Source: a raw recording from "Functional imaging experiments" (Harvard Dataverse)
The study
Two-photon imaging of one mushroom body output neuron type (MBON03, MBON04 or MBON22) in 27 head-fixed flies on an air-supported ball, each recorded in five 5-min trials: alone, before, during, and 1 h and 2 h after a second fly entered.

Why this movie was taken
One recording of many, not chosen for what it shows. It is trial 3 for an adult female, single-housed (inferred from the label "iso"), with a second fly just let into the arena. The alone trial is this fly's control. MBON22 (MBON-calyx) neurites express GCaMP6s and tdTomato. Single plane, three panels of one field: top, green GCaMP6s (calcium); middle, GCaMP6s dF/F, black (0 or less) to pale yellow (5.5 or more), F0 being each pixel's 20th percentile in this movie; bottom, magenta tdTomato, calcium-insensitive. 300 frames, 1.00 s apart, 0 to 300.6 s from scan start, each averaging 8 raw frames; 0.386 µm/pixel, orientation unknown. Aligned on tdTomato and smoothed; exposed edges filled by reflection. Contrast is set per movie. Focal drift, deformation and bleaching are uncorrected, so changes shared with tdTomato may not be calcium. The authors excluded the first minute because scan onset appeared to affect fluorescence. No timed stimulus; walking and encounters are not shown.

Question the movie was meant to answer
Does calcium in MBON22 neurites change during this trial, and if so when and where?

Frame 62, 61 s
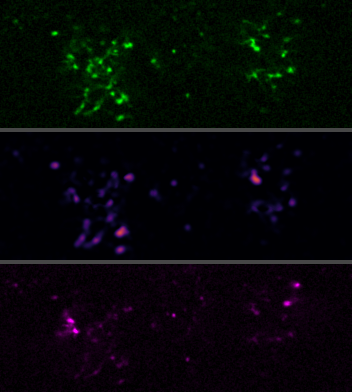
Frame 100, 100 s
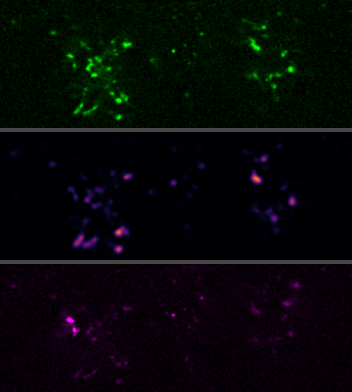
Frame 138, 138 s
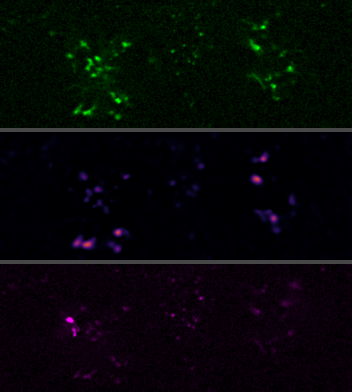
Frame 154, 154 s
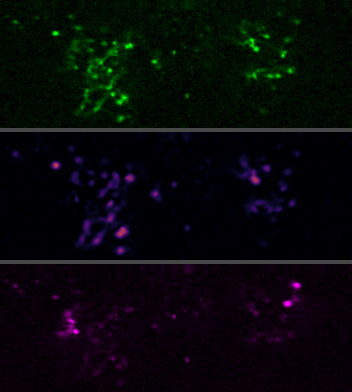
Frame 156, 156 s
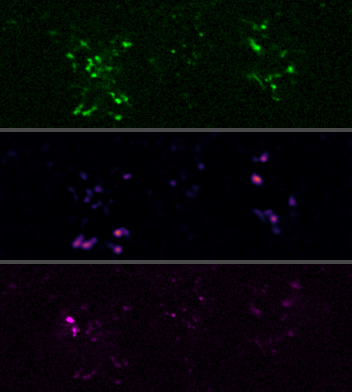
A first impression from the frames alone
Outer sites in the two hemispheres share slow calcium swings that the rest of the labelled arbor does not follow. In the frames, the left patch and right outer sites gain and lose GCaMP6s together over roughly 10-40 s (high near 64-74, 102-113, 226 and 258 s; low near 97, 139 and 280-285 s). The inner swellings and varicosity mostly follow tdTomato and focus. One bilaterally projecting neuron should not easily show active and inactive terminals side by side unless its branches are compartmentalised or gated by local input. Inference: the outer sites carry an infraslow state signal (arousal, walking, internal state), through either a second bilateral cell or locally controlled branches. The background does not predict two independent calcium compartments within this label.

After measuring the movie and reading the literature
A second, bilaterally synchronous signal in MBON22-labelled brain tissue
In one fly's brain, bright spots mostly at the outer edges of the labelled branches on the left and right brighten and dim together in calcium over tens of seconds while the other branches stay nearly steady, possibly because a second pair of cells is labelled along with the intended neuron.

MBON22 is one neuron per hemisphere whose terminals cross to both sides, so everything labelled in this field might be expected to share one or two related time courses. In this fly it does not. The tests that would say why, a single-cell label and a confocal stack of this driver, could not be run.

The focal plane moves a great deal, and most of the visible flicker is focus. The tdTomato pattern records that movement as a one-dimensional path, so each frame can be compared with others at the same depth. After that comparison the main arbor varies by 5-7%, while the outer sites vary by 27-42%, left and right together at zero lag (r=0.81 before the large focal shift, 0.98 after it), well beyond shifted controls. Frames 258 and 281 have nearly the same tdTomato image, yet outer GCaMP falls threefold on both sides, against about 7% for outer tdTomato and 13-20% for inner GCaMP. The reader's times are right, and the result holds under every depth model tried. Averaging eight raw frames, rigid alignment and smoothing can blur brief jumps, but cannot easily make two same-depth frames differ threefold in green alone. Clipped tdTomato could hide part of a red change. Left-right coupling recurs in 4 of 4 other trials of this fly; its excess over the arbor is large alone and before the partner, small at 1 h and 2 h. So it is very probably calcium, and it does not require the second fly.

Testing each spot against the opposite side's outer trace, 17 of 17 tdTomato-rich off-midline spots in this movie (4 early, 13 late) follow it and 0 of 61 others do. Over all trials the counts are 36 of 41 and 3 of 188, with sites counted repeatedly. Against this, 0 of 10 tdTomato-rich midline puncta follow it, so the ratio is not sufficient, and the rank correlation is significant in only one of six segments. I infer a second labelled cell pair (about 75%); driver lines are known to vary in expression and carry off-target cells. One neuron with separately active branches remains possible (about 20%), as local activity is known elsewhere in the mushroom body.

Arousal, walking or internal state as the content is untested. Published walking-related activity in the fly brain would make it ordinary if true.

The nearest paper opened describes MBON22 anatomy only; what is left as new is two calcium time courses inside one MBON22 label, in one fly. The record does not mention it, and I could not find the paper. The practical value is a caution: a mask over the whole field would blend a steady signal with a strongly fluctuating one. Other MBON22 flies and the ball records are the next checks.

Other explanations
1. One MBON22 per side with functionally separate branches (locally gated, or axon vs dendrite): about 20%. Local activity within one neuron is known in the mushroom body (APL), and a membrane-targeted tdTomato could weight branches differently. Against: the large ratio gap in trial 3 and the two kinds of spots intermingling.
2. Focal drift, deformation, bleaching or image processing: about 3%. Same-depth frames differ threefold in outer GCaMP with about 7% change in tdTomato; left-right agreement holds in 5 of 5 trials; tdTomato at the same spots mostly does not follow the opposite trace. Saturated pixels hide some tdTomato change.
3. Laser onset: unlikely; frames 1-60 excluded, swings continue to 300 s.
4. Arousal, walking or internal state as content (reader's inference): untested; no behaviour record here. Compatible with zero-lag slow swings and with published walking-related activity.
5. Response to the partner: disfavoured by the alone trial. The smaller excess at +1h and +2h could be time under the microscope, bleaching, raised baseline or company; one fly cannot separate these.

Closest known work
PMC4273437 (opened), nearest: MBON22/MB-CP1 is one cell per hemisphere, dendrites in calyx, pedunculus and lateral horn, terminals bilateral in crepine; drivers MB622B and MB242A. Same neuron, anatomy only. Left as new: two calcium time courses within an MBON22 label, in one fly.
PMC4273436 (opened): uses MB242A; warns of expression differences between cell types and off-target cells. Same general caveat, not this case.
PMC7541083 (opened): local activity in APL. Same idea as rival 1, different neuron.
PMC10168698 (opened): brain-wide walking-related activity; nothing on MBON22 in the passages returned.
PMC7582864 (opened): mushroom body and social attraction; my imaging and MBON terms matched only the reference list.
PMC10945696 (opened): drivers for atypical MBONs; no match for the MBON22 names.

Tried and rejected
Raw GCaMP traces (large focal jumps at 171-188 s and many brief ones) and the direct GCaMP/tdTomato ratio over time (tdTomato saturates) were rejected for depth-matched residuals, with tdTomato, a midline punctum (r -0.11 to 0.07 with outer) and inner sites as controls. Shared depth as the cause was rejected by partial correlation, shift nulls and varied depth models. A first spot test seeded each side with the left outer trace, so left spots were partly correlated with themselves, and its plots left out the midline; it was replaced by an opposite-side test with the midline reported. Dependence on the second fly was rejected by the alone trial.

